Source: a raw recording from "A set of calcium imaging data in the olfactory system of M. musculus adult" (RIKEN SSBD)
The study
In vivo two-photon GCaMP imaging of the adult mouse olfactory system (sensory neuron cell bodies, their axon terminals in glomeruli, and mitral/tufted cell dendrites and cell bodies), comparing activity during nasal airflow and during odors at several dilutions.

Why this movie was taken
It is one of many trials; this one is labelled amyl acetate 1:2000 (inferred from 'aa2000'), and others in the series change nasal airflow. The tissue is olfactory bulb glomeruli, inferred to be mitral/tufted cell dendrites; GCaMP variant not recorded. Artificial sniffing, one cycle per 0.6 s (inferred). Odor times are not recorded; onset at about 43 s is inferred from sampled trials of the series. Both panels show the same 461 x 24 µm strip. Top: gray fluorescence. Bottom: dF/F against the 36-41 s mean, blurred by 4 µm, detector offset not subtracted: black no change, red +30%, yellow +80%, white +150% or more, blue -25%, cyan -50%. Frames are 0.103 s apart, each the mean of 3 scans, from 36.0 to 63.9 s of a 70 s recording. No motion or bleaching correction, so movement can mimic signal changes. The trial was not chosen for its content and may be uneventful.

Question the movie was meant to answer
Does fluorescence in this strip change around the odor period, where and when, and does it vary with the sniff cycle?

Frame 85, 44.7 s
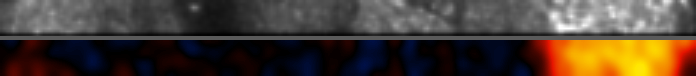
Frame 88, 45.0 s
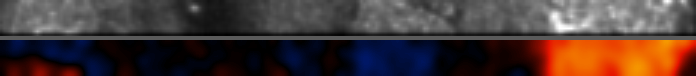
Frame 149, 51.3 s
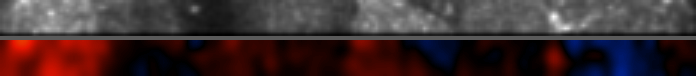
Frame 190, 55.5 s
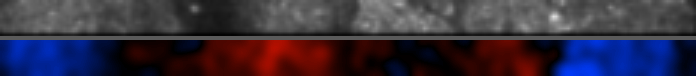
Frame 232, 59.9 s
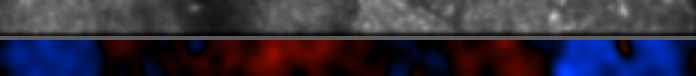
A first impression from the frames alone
Sniff pulses persist while mean calcium sinks below baseline, then pulses and mean drop together. Frames and kymograph: after peaking near +135%, this glomerulus crosses its pre-odor mean near 49 s. It keeps pulsing at about 0.6 s, in step with the end glomerulus, while its floor falls to around -15%. Near 55.2 s the pulses vanish and the level steps down again. Before odor it had no evident sniff rhythm, so the pulses are probably odor-driven. Inference: phasic excitation and a tonic drop coexist and are separable. Simple loss of receptor drive would be expected to shrink the pulses as the mean falls. Candidates are tonic presynaptic or lateral inhibition under phasic input, or removal of a resting tonic drive. Notes report a similar fall during increased airflow without a preceding load, which argues against a pure after-effect of firing. Slight displacement, slow fluorescence loss or hemodynamic absorption could add to the drop.

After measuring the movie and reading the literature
Shrinking sniff pulses on a suppressed glomerulus floor
In one odor trial, one smell-responsive spot in a mouse's olfactory bulb kept flickering with each artificial sniff after its average calcium fell below its resting level, but the flicker shrank as the average fell, as if a fading smell response sat on top of silenced resting activity.

First, what is missing: one glomerulus in one odor trial, no repeat, no reference channel, no odor trial without possible airflow change. The cause is therefore untested.

The glomerulus that responds most strongly to amyl acetate peaks after 43 s, then sinks through its pre-odor level at about 49 s while still pulsing once per artificial sniff. Its mean goes from about zero at 49.2 s to -14% at 54.6 s, with a 1.66 Hz pulse well above off-frequency noise. Before odor it has no detectable sniff rhythm, although the same measure finds one in the end glomerulus. After about 55.2 s the pulses vanish, the level falls to -20%, and recovery takes many seconds. Shifts are sub-pixel and neighbours stay near baseline or brighten, so drift, bleaching and general absorption are unlikely; a small focus change is not excluded.

The first reader proposed that phasic excitation and a tonic drop coexist and are separable. Coexistence holds: for every calcium decay tried, the level under the pulses is already below baseline by 49.5 s. Separability is not shown. The pulses do not persist unchanged; they roughly halve between 49 and 54.6 s as the mean falls (r 0.98, five non-overlapping windows; 0.97 after removing a linear trend). The line reaches zero pulse at about -0.26, somewhat below the -0.20 seen once pulses stop and the -0.23 of the airflow trial.

A strictly fixed floor is not established either. Holding it at -0.198, the ratio of mean to pulse falls from 2.5 to 1.4, and with measured decay times the floor sinks a further 5-7%. A residual early response or a deepening suppression would do this, so that rival keeps substantial weight.

The responder's slow irregular swings, present before stimulation, shrink about fivefold in odor and threefold in airflow (2 of 2 trials). A control glomerulus, G3, also loses about half in odor by this measure, but not in airflow. In airflow the responder drops to a similar level with no preceding excitation and no pulses (1 of 1), which argues against a pure after-effect of firing. The preferred inference is that resting, non-sniff-locked activity is silenced, and an adapting sniff-locked odor response rides on the lowered floor. Mitral/tufted calcium cannot say where the silencing arises.

The nearest opened paper, PMC8059884, reports adapting, suppressive and biphasic multi-inhalation responses, with calcium suppression mostly tracking reduced glutamate. Baseline-dependent suppression is in PMC6597857 and peripheral habituation in PMC4585128. What remains is pulse amplitude followed below baseline beside an airflow-only trial. The source paper could not be read and may show this trace.

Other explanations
1. A tonic drop that deepens through the odor, partly independent of the pulses (about 28%, raised). For: the implied floor sinks by 0.05-0.07 with measured decays, and the mean falls faster than the pulses; the airflow drop also deepens slowly, -0.1 at 44.5 s to -0.2 at 47.9 s. Against: pulses shrink in parallel, and the final level is no lower than in airflow. A slow calcium tail from the large early response could mimic it.

2. Pure after-effect of strong firing (about 8%). For: large early peak, slow recovery. Against: the drop occurs in airflow with no preceding excitation (1 of 1).

3. Motion, focus, bleaching or blood absorption (about 4%). Against: sub-pixel shifts, neighbours flat or rising, sharp borders, partial recovery. For: within-ROI correlation falls to 0.86-0.87 and small focus change is not excluded.

About 5% is left for unlisted causes. In any of these the source of silencing is untested: lateral or presynaptic inhibition, receptor-level inhibition, or loss of tufted-cell drive.

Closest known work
Nearest: PMC8059884 (opened, passages), glutamate and calcium in mitral/tufted glomeruli over repeated inhalations. It reports adapting, suppressive (7.2%) and biphasic excitatory-plus-suppressive (3.5%) glutamate responses, respiration-coupled and tonic signals, and mitral/tufted calcium suppression mostly accompanied by reduced glutamate. Same: adaptation and below-baseline suppression in one glomerulus. Left as new: per-sniff amplitude followed against a mean below baseline, beside an airflow-only trial of the same glomerulus (not in the passages read).

PMC6597857 (opened, passages): artificial inhalation at 0.25 Hz; detecting suppression, also seen with clean air, depends on baseline activity. Differs: single-inhalation averages.

PMC8474650 (opened, passages): output glomeruli with on/off, polarity-changing (18/500) and suppressed (9/500) responses. Differs: repeated odor pulses.

PMC4585128 (opened, passages): habituation after 30 s odor attributed to the periphery. Differs: wide-field.

PMC3027679 (opened, passages): odorless airflow patterns rat mitral/tufted firing. Differs: electrophysiology.

PMC3610170 (opened, passages): sniff-linked mitral/tufted imaging; no matching below-baseline pulsing found.

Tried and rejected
Gray-panel motion: at most 0.35 display px in windows after 48 s; one 44-46 s window during the bright peak gave 0.45 px (two earlier registration attempts crashed or were cut off). Detector offset: subtracting 0.04 deepens the later drop to -0.23 without changing the pattern; sub-regions all show it, r 0.91-0.99. Projection and averaging: each frame is the mean of 3 scans, which attenuates a 0.6 s rhythm by about 5%, and the strip is a single plane, so neither creates pulses or the drop; the 28 s excerpt omits the start and end of the 70 s recording, so earlier history and full recovery are unseen. Smoothing is spatial only. dF/F against 36-41 s sets zero at a period with resting activity, which is why 'below baseline' needs care. Constant-amplitude pulses: rejected, amplitude roughly halves. Strict fixed floor: not established. 'G3 slow swings unchanged' from the first version: withdrawn, measure-dependent.

